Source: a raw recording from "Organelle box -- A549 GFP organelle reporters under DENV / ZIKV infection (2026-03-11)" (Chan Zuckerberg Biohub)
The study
Live A549 human lung adenocarcinoma cells, each well carrying one GFP-tagged organelle marker, were imaged in 3D every 6 h on a spinning-disk confocal in two uninfected wells, a Dengue-virus well and a Zika-virus well. The archive states no hypothesis; the design allows organelle markers and cell shape to be compared across these conditions.

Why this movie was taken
It is one of 9 fields from the Zika well (D4) with this marker, not chosen for what it shows. Left panel: GFP-tagged RPL36, a ribosome marker, as a maximum projection that may not span the whole cell depth, shown with gamma 0.7 and fixed contrast; the brightest parts can saturate. Right panel: label-free phase of the same field, one plane. Scale 0.353 µm per pixel; no scale bar is mentioned. There are only 4 frames, at 0, 6, 12 and 18 h after the first; filming began a few hours after virus was added, exact delay and dose not given. No channel shows which cells are infected. Cells can move, divide or detach unseen between frames. Bleaching, drift and focus are uncorrected. Fields of one well may overlap and are not independent replicates.

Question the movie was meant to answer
Over 18 h in a Zika-virus-exposed well, do the distribution and brightness of GFP-RPL36, and the shape, number and position of the cells, change or stay the same?

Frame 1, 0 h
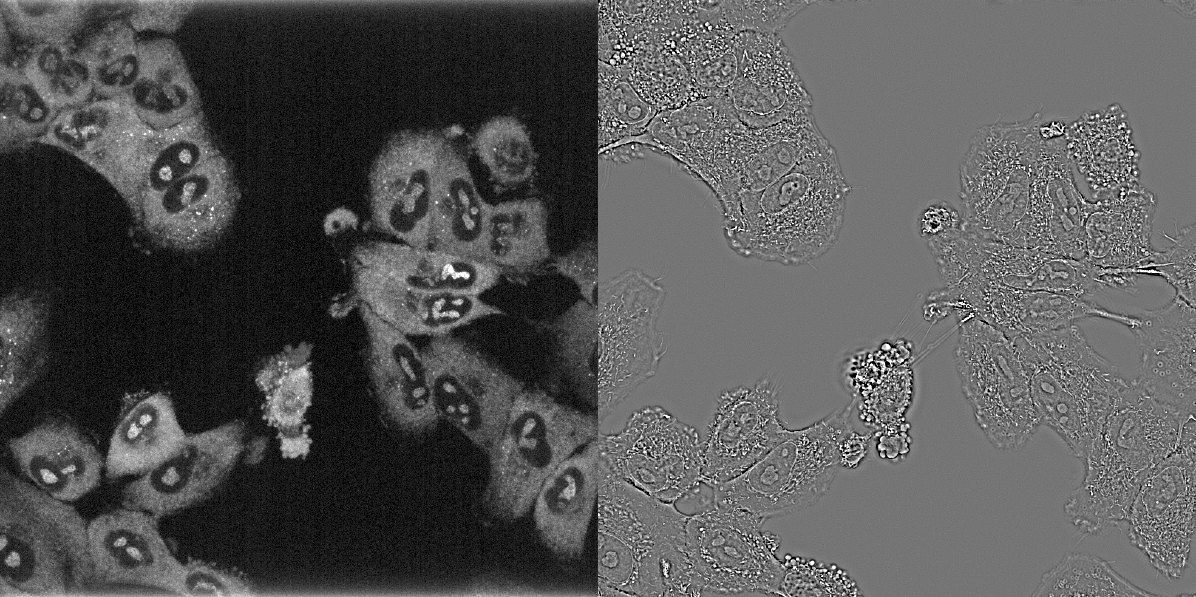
These A549 epithelial cells are making ribosomes, and GFP-RPL36 marks both ends of that pathway. RPL36 is a large-subunit protein: it is known to be made in the cytoplasm, imported into the nucleus, built into pre-60S particles in the nucleolus, then exported to translate mRNA. Most cells fit this cycle, with one to several bright, round or lobed nucleoli in a dark nucleoplasm and diffuse signal through the cytoplasm, where mature ribosomes and any unassembled protein cannot be told apart. Nucleolar brightness varies between neighbours, perhaps through differences in expression or ribosome production. Some cells also hold cytoplasmic puncta of unknown identity, possibly lysosomes or aggregates.

Zika's positive-strand RNA depends on host ribosomes at the ER, where the virus also replicates, so the experiment probes whether exposure alters ribosome distribution or cell survival. Filming began within hours of exposure, and no marker identifies infected cells.

Most cells are spread and joined in islands with open substrate between them. One isolated cell between the islands is shrunken and covered in blebs, with thin fibres running toward its neighbours and no clear dark nucleoplasm; it could be dying, or only contracted and poorly spread. Another blebbed cell sits at the island's edge. Beaded, contracted cells are also present at this time in uninfected wells, so this state cannot be assigned to Zika.

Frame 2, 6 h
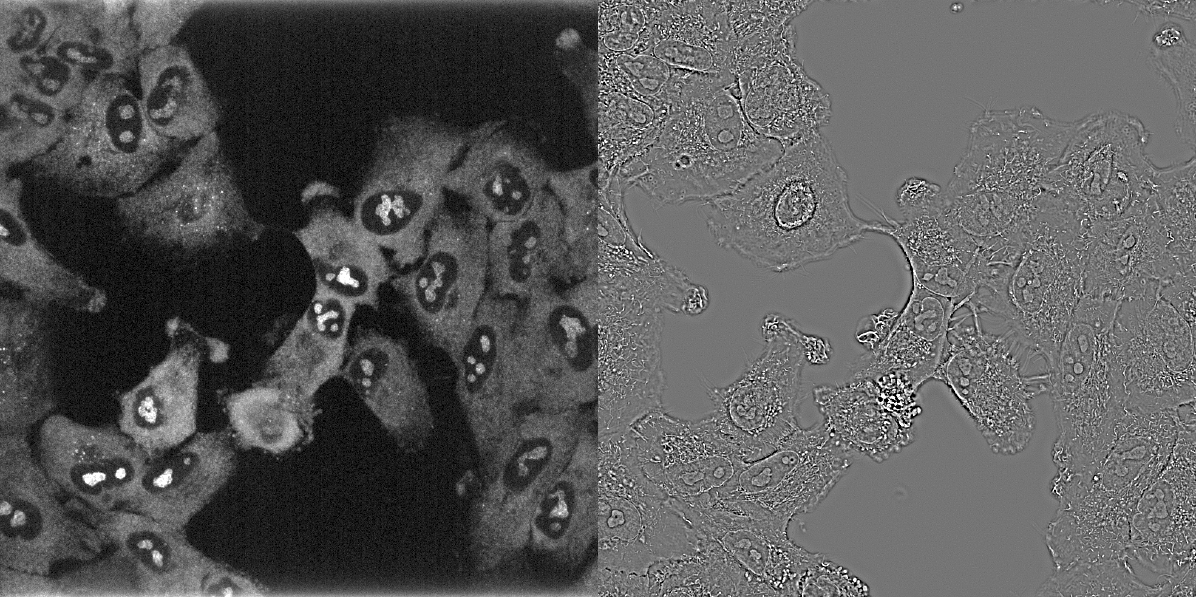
Over these six hours the A549 cells mainly migrate, spread and rearrange their contacts, while ribosome assembly sites stay intact in most of them. Two cells with very bright nucleoli, probably the adjacent pair seen in the right-hand island at 0 h, now stretch into the gap and form a bridge. A thin process joins this bridge to the left island, and its smooth, concave free edge suggests actomyosin tension between adhesion sites.

The bridge meets a blebbed cell that is broader and smoother than the isolated one at 0 h. If it is the same cell, it has partly re-spread, which argues against death.

RPL36 still fills lobed nucleoli within dark nucleoplasm. Its typical signal per unit of cell area falls by about a fifth while cells come to cover about 60% of the field instead of 46%. Uninfected fields dim by roughly 10 to 25% over the same interval, so thinner, flatter cells or bleaching are likelier causes than Zika. One spread cell at the left island's edge is an exception to the nucleolar pattern: it lacks clear bright nucleoli, and phase shows a sharply outlined, granular nucleus. Early mitosis, nuclear stress or incomplete projection depth could explain this. None of these changes identifies infection.

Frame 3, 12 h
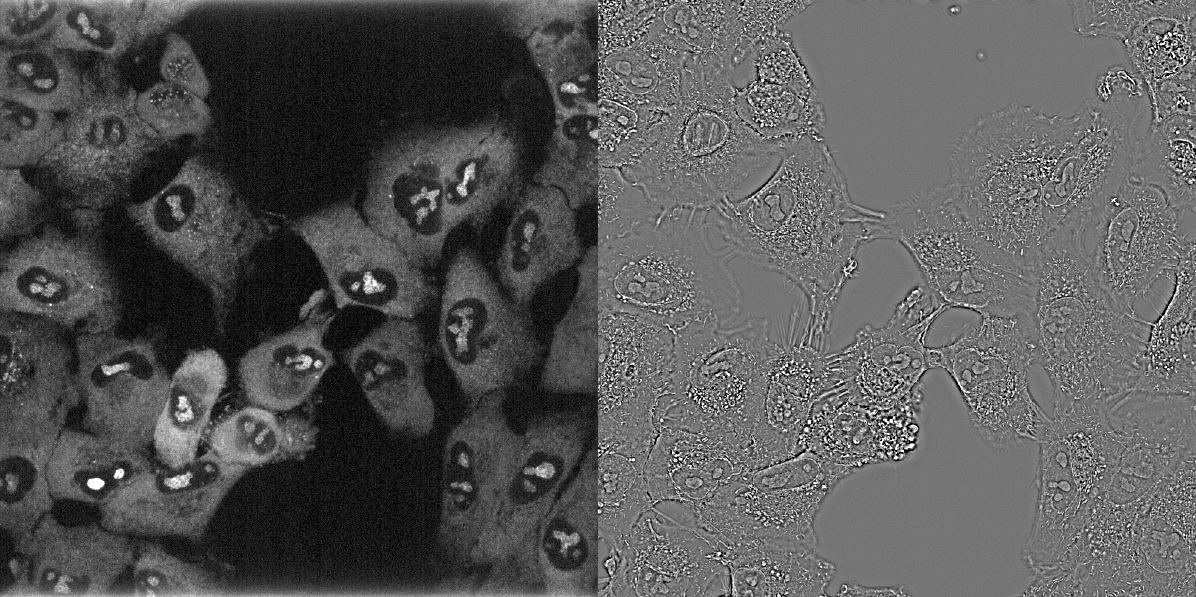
The A549 cells keep remodelling their islands, and ribosome assembly sites persist in most of them. The bridge has partly come apart: its lower cell, probably the same one by its bright nucleoli, has drawn back into a compact shape with fibres at its rear, leaving an opening beside its former partner. That suggests contractile retraction outpacing adhesion. Other cells have crept into the left-hand gap, narrowing it.

The blebbed cell next to the lower cell now shows dark nucleoplasm and distinct, modest nucleoli, which were unclear at 6 h, though its margin is still blebbed in phase. If it is the same cell, its viability looks more likely, but a change in height or focus could also unmask the nucleus.

The cell without clear nucleoli has probably regained them: a cell lying about 8 µm from its place, again reaching toward the right island, now has a lobed nucleolus in dark nucleoplasm. A flat neighbour about 40 µm away, probably one with two clear round nucleoli at 6 h, now has the sharply outlined nucleus and faint nucleoli instead. Two small cells at the island's edge lie where a cell with lobed nucleoli sat at 6 h, and many fine RPL36 puncta fill their nuclear areas. They are probably daughters of an unseen division rebuilding nucleoli, although stress can also fragment nucleoli. In one cell of the left-hand group, the larger nucleolus, lobed at 6 h, is now a smooth, very bright oval that shrinks from about 28 to 20 µm². RPL36 shows no field-wide redistribution that would suggest a shared response to Zika.

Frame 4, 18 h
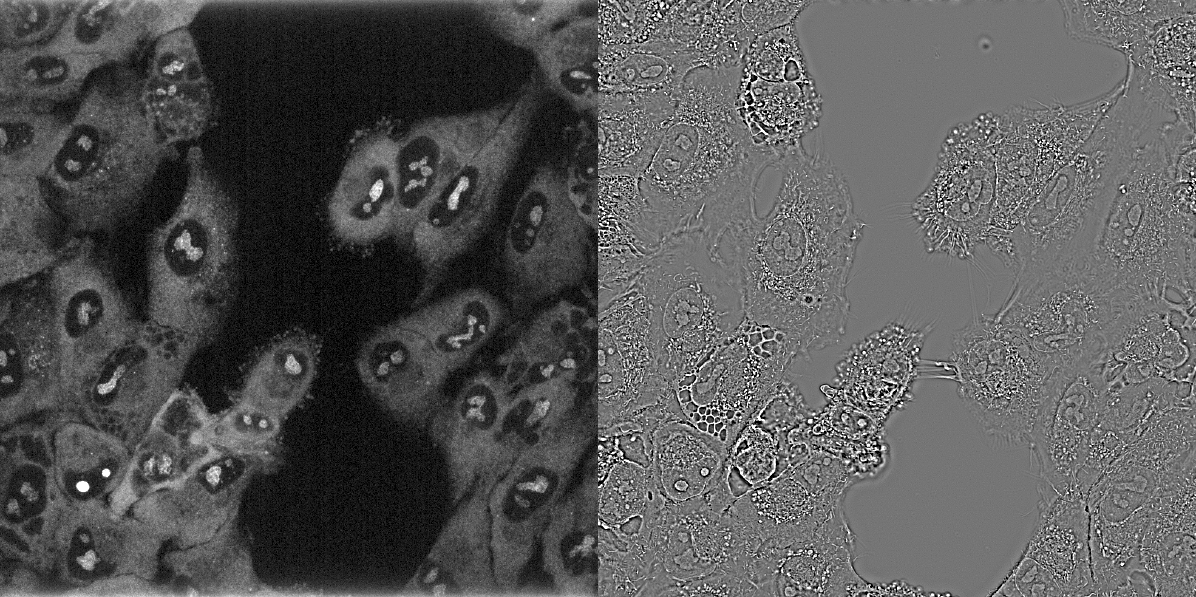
Several A549 cells now have cytoplasm crowded with large round vacuoles, the clearest new change in the movie. RPL36 is excluded from these compartments, many of them 3 to 5 µm wide, and phase outlines them sharply in cells of both islands. One is probably the bright elongated cell seen at 12 h, its ribosome-rich cytoplasm squeezed into strands between vacuoles. Three uninfected fields at this time show at most a few small hollows, while two other fields of the Zika well hold similar vacuolated cells. In human myoblasts, Zika causes paraptosis-like vacuolation linked to the ER (PMC7508361). That is probably happening here, but swollen endolysosomes or a difference between wells could look similar, and infection is unmarked. Nucleoli persist in vacuolated cells whose nuclei are visible, so nucleolar ribosome assembly sites have not broken down.

The two bridge cells have separated. The upper one has probably pulled back against the right island, and both are compact with beaded edges, consistent with retraction outpacing adhesion. The lower one is not free: several taut fibres about 15 µm long still tie it to another cell of the right island, which it touched directly at 12 h.

The punctate pair now contains clear nucleoli, with a few puncta left in one cell, which fits daughters rebuilding nuclei after an unseen division; vacuoles have also appeared in both. The neighbour with weak nucleoli, if correctly followed, has regained distinct ones, arguing against lasting nucleolar stress. The cell with two smooth, very bright nucleoli keeps them, now smaller and rounder.

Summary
A549 cells make RPL36 in the cytoplasm, import it and assemble it into pre-60S particles in nucleoli, then export these for translation. GFP-RPL36 shows both ends of this route: bright nucleoli in dark nucleoplasm, and diffuse cytoplasm that mixes ribosomes with any free protein. Most cells keep this pattern from 0 to 18 h. Meanwhile the islands are remodelled. By 6 h, two cells with bright nucleoli span the gap; by 12 h the lower one has drawn back, and by 18 h both are compact with beaded edges, the lower one still tied to the right island by thin fibres, consistent with contraction outpacing adhesion. A blebbed cell, isolated at 0 h, is probably the one that is broader at 6 h and has clear nucleoli by 12 h, so blebbing need not have meant death. At 18 h, several cells in both islands hold large vacuoles that exclude RPL36, while visible nuclei retain nucleoli. Similar vacuoles appear in two other fields of this well and not in three uninfected fields, which favours Zika-driven ER vacuolation without proving it; endolysosomal swelling or a well effect remains possible.

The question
The movie answers partly. RPL36 keeps its nucleolar and cytoplasmic distribution in all four frames. Its typical signal per unit of cell area falls by about a quarter over 18 h, mostly before 6 h, but two uninfected fields fall as much, so spreading or bleaching is a better explanation than Zika. Shape and position change clearly: cells migrate and spread, the bridge forms (6 h) and separates (12 to 18 h), and vacuoles displace cytoplasmic RPL36 locally (18 h). Cells cover 46% of the field at 0 h and 62% at 18 h, and visible nuclei rise from roughly 25 to 33, so there is no widespread loss; divisions, losses and entries cannot be separated across six-hour gaps. The vacuoles are the one change that distinguishes the Zika fields examined from the uninfected ones. Infection of individual cells is unmarked, and fields from one Zika well are not independent replicates.

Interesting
1. Vacuolation affects some cells and spares neighbours at 18 h. It could mark advanced infection or local stress. The vacuoles are certain, their cause is not, although their absence from three uninfected fields favours infection. Staining for Zika envelope protein or NS3, with ER and LAMP1 markers, in infected and uninfected wells would test this.

2. One lower-left cell, probably the same from 6 to 18 h, changes from a lobed nucleolus beside a small round one to two smooth, very bright nucleoli by 12 h, which are smaller and rounder at 18 h (the larger shrinks from about 28 to 20 to 15 µm²). Reduced RNA polymerase I activity or nucleolar fusion could round them; Zika disrupts nucleoli in neural progenitors (PMC5709411), but rounded, bright nucleoli also occur in uninfected fields, and saturation hides internal structure. Confidence in the shape is high, in identity moderate, in mechanism low. EU labelling of new rRNA with fibrillarin and UBF staining would help.

3. The blebbed cell probably recovers by 12 h, the former bridge cells have beaded edges at 18 h, and beaded cells are also present in uninfected wells at 0 h, so blebbing may reflect contractility or reversible stress. Identity is uncertain. Imaging every few minutes with a caspase reporter, a membrane-integrity dye and myosin inhibition could separate these.

